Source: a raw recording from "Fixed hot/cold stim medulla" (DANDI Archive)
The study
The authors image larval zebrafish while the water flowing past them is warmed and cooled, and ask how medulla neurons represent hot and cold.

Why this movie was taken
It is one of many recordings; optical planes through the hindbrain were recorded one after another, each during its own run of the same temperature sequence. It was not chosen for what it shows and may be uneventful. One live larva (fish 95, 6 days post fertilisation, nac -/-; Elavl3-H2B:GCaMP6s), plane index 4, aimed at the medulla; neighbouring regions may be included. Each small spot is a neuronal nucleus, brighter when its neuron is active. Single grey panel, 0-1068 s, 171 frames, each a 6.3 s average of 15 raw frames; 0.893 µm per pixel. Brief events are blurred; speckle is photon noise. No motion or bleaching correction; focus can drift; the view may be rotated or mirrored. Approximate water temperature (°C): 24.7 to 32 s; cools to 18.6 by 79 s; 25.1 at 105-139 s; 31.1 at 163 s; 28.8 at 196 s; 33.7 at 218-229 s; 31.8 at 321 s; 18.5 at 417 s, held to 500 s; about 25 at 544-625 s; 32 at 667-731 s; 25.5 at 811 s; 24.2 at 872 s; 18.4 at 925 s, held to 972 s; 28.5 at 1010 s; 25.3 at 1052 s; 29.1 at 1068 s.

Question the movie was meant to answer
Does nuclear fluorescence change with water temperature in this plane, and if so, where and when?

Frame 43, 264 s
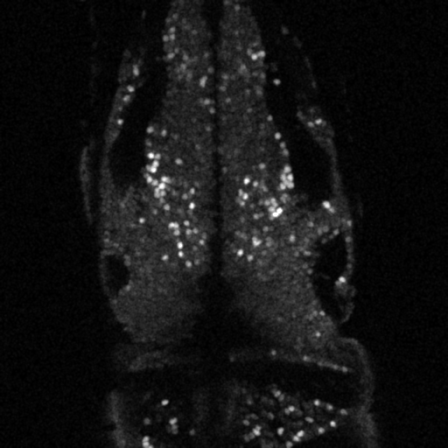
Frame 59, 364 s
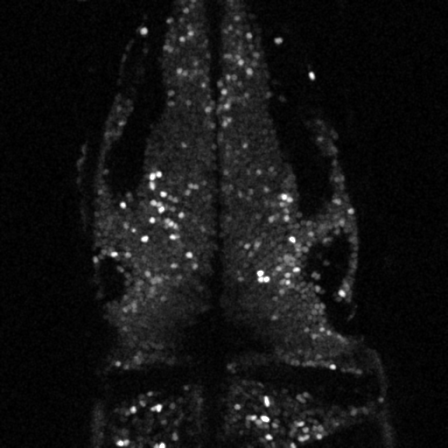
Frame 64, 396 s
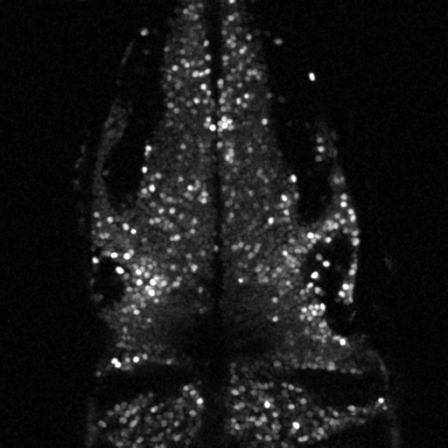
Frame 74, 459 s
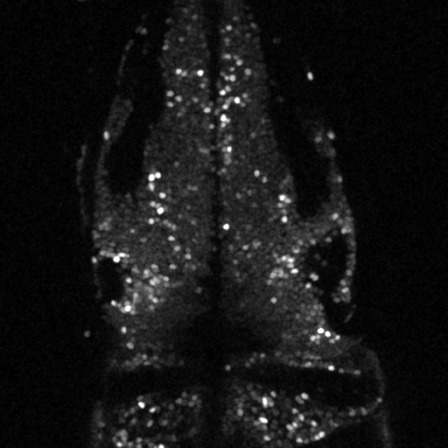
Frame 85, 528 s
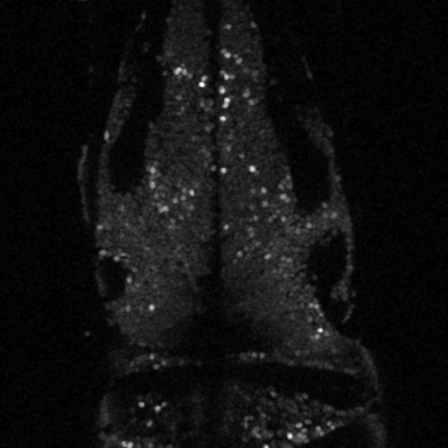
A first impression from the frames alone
Caudal neurons dim as warming begins and recover as soon as cooling begins, following direction more than level. Seen: in closely matching planes these nuclei dim on three warmings (frames 23-26, 103-105, 169-171), while neurons medial to the caudal pockets hold or brighten. They rebrighten from frame 118, when the water is only just below 32 °C. They therefore dim below 30 °C on warming but recover above 30 °C on cooling. Inference: inhibition by warming with release on cooling, or excitation by falling temperature. A fixed cold threshold does not explain this, and opposite changes in one plane rule out a uniform thermal effect on the sensor. Slight motion of the caudal brain is the main alternative.

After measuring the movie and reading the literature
Caudal hindbrain neurons quieten as water warms
In one optical plane of one zebrafish larva, 44 of 70 measurable neurons in the caudal hindbrain lost over 40% of their calcium signal within about 13 seconds of warming from about 26 to 30 °C, and most of these dimmed again on two later warmings, but the idea that they follow the direction of temperature change more than its level did not hold up.

The first reader proposed that caudal hindbrain neurons dim as warming begins, recover as cooling begins, and follow direction more than level. The dimming holds. The direction claim does not.

Tests that went against that claim come first. With whole epochs held out, fast direction predicts worse than the mean (R2 -0.48) while level reaches 0.46, and adding direction to level helps in only 12 of 44 cells. A fourth warming, frames 34 to 36, brightens 28 of the 44 cells. The cooling from 321 s brings no recovery. At similar depth, cooling frames are brighter than warming frames in one pair (28 of 44 cells) but not in others (23 of 44), and cells that do not dim show the same difference. My earlier in-sample fit favoured a direction term; held-out testing did not bear it out. No adjacent plane or other larva repeats the finding, and there is no tail record.

What is seen: the focal plane moves with temperature history, so frames were matched by the texture of dim nuclei. From frame 24 to 26, with almost no depth change, caudal nuclei fall to a median 0.55. Of 70 nuclei with a measurable baseline, 44 lose over 40%. On warmings not used to choose them, 36 of 44 dim at frames 169-171 and 33 of 44 by frame 105, the latter partly burst decay. At held 32 °C, 38 of 44 are below their held 25 °C signal, while the other 51 cells are, if anything, brighter. Seven nuclei brighten as the 44 dim, which with a background change of at most about 8% across frames 23-26 argues against a uniform indicator effect.

Recovery is partial. From frame 117 to 119-120, 30 of 44 rise, median 1.41, reaching about 0.55 of baseline. Mid hindbrain and front do not rise, though a weak rostral signal does, so arousal or slight drift may contribute.

The best reading is warm-suppressed cells following temperature level or temperature relative to a two-minute baseline; an error of several seconds in the temperature log would decide between these. Cause is untested: inhibition and loss of cool drive look alike here.

The averaging and lack of motion correction coarsen timing but would not produce opposite changes in neighbouring nuclei of a matched plane.

The nearest paper I opened shows warm-silenced, cool-driven C-fibres in mouse skin (PMC7272120). What is left as new is a central case in one larva and one plane. No source paper was found.

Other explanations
1. Focus shift alone: about 10% for the dimming, 25% for the recovery. For: z follows temperature history, and frames 117-120 drift by 0.21 in z. Against: dimming at dz 0.05 with the same nuclei identifiable; recovery also against frames 45-50 at similar z (33 of 44).
2. Direction coding, the first reader's reading: about 12%. For: 30 of 44 cells rise at 117->119-120, and 105->119 is 28 up / 16 down; indicator decay would push the other way. Against: held-out tests, 34->36, the cooling from 321 s, and the 171->118 pair.
3. Motor or arousal activity for the 118-120 rise: about 30%. For: it fails on the cooling from 321 s; some chain cells are also bright after the burst at 99-101; the other 51 cells share the 105->119 difference. Against: mid hindbrain and front do not rise.
4. Thermal effect on the indicator: under 5%. Background changes by at most about 8% across frames 23-26 and 7 nuclei brighten.
5. Regression to the mean, since the 44 were chosen for dimming: it inflates 24->26 only. The all-nuclei fall (0.55) and the later warmings do not depend on that choice.

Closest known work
Nearest: PMC7272120 (opened, passages read). Mouse skin C-fibres with ongoing cool-driven firing are progressively silenced by warming and seem to adapt to background temperature. Same: warming suppresses ongoing activity. Different: peripheral fibres, mouse, electrical recording. Left as new: the same kind of response in caudal hindbrain nuclei of one larval zebrafish.
PMC12151342 (passages read): larval zebrafish; swim initiation depends on absolute temperature and its change. Different: behaviour and mixed thermal-motor neurons; no warm-suppressed caudal chain in the passages read.
PMC13171105 (passages read): mouse cold-selective spinal projection neurons. Different: species, site, preparation.
PMC10624821 (passages read): Drosophila neurons tracking rate of change in either direction. Different: onset responses.
PMC3047576 (abstract only): TRPM8 output below 28.4 °C.

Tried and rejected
Direction as main driver: rejected by held-out fits. My own first fit, in-sample, suggested a small added direction term; it did not survive held-out testing. Unmatched frames: rejected for depth. Cells picked as brighter at frame 120: circular, not used as evidence. Frames 99-101 and 160-161: bursts, left out or modelled. Planes 13 and 14: texture match too low. Cooling at 163-196 s against held 32 °C: mixed (109->31 1.38, 108->30 1.07, 107->29 0.87). Warming below 25 °C, 83->86: 0.48 but dz 0.36, not counted.

Processing: 6.3 s averaging with no motion correction blurs bursts and coarsens timing to one frame, and could blend a burst's decay into frames 102-105; 0.8 px smoothing and fixed contrast cannot create dimming in some nuclei and brightening in others. Drift between planes could, which is why texture-matched frames were used. Saturated pixels are 0.05%.

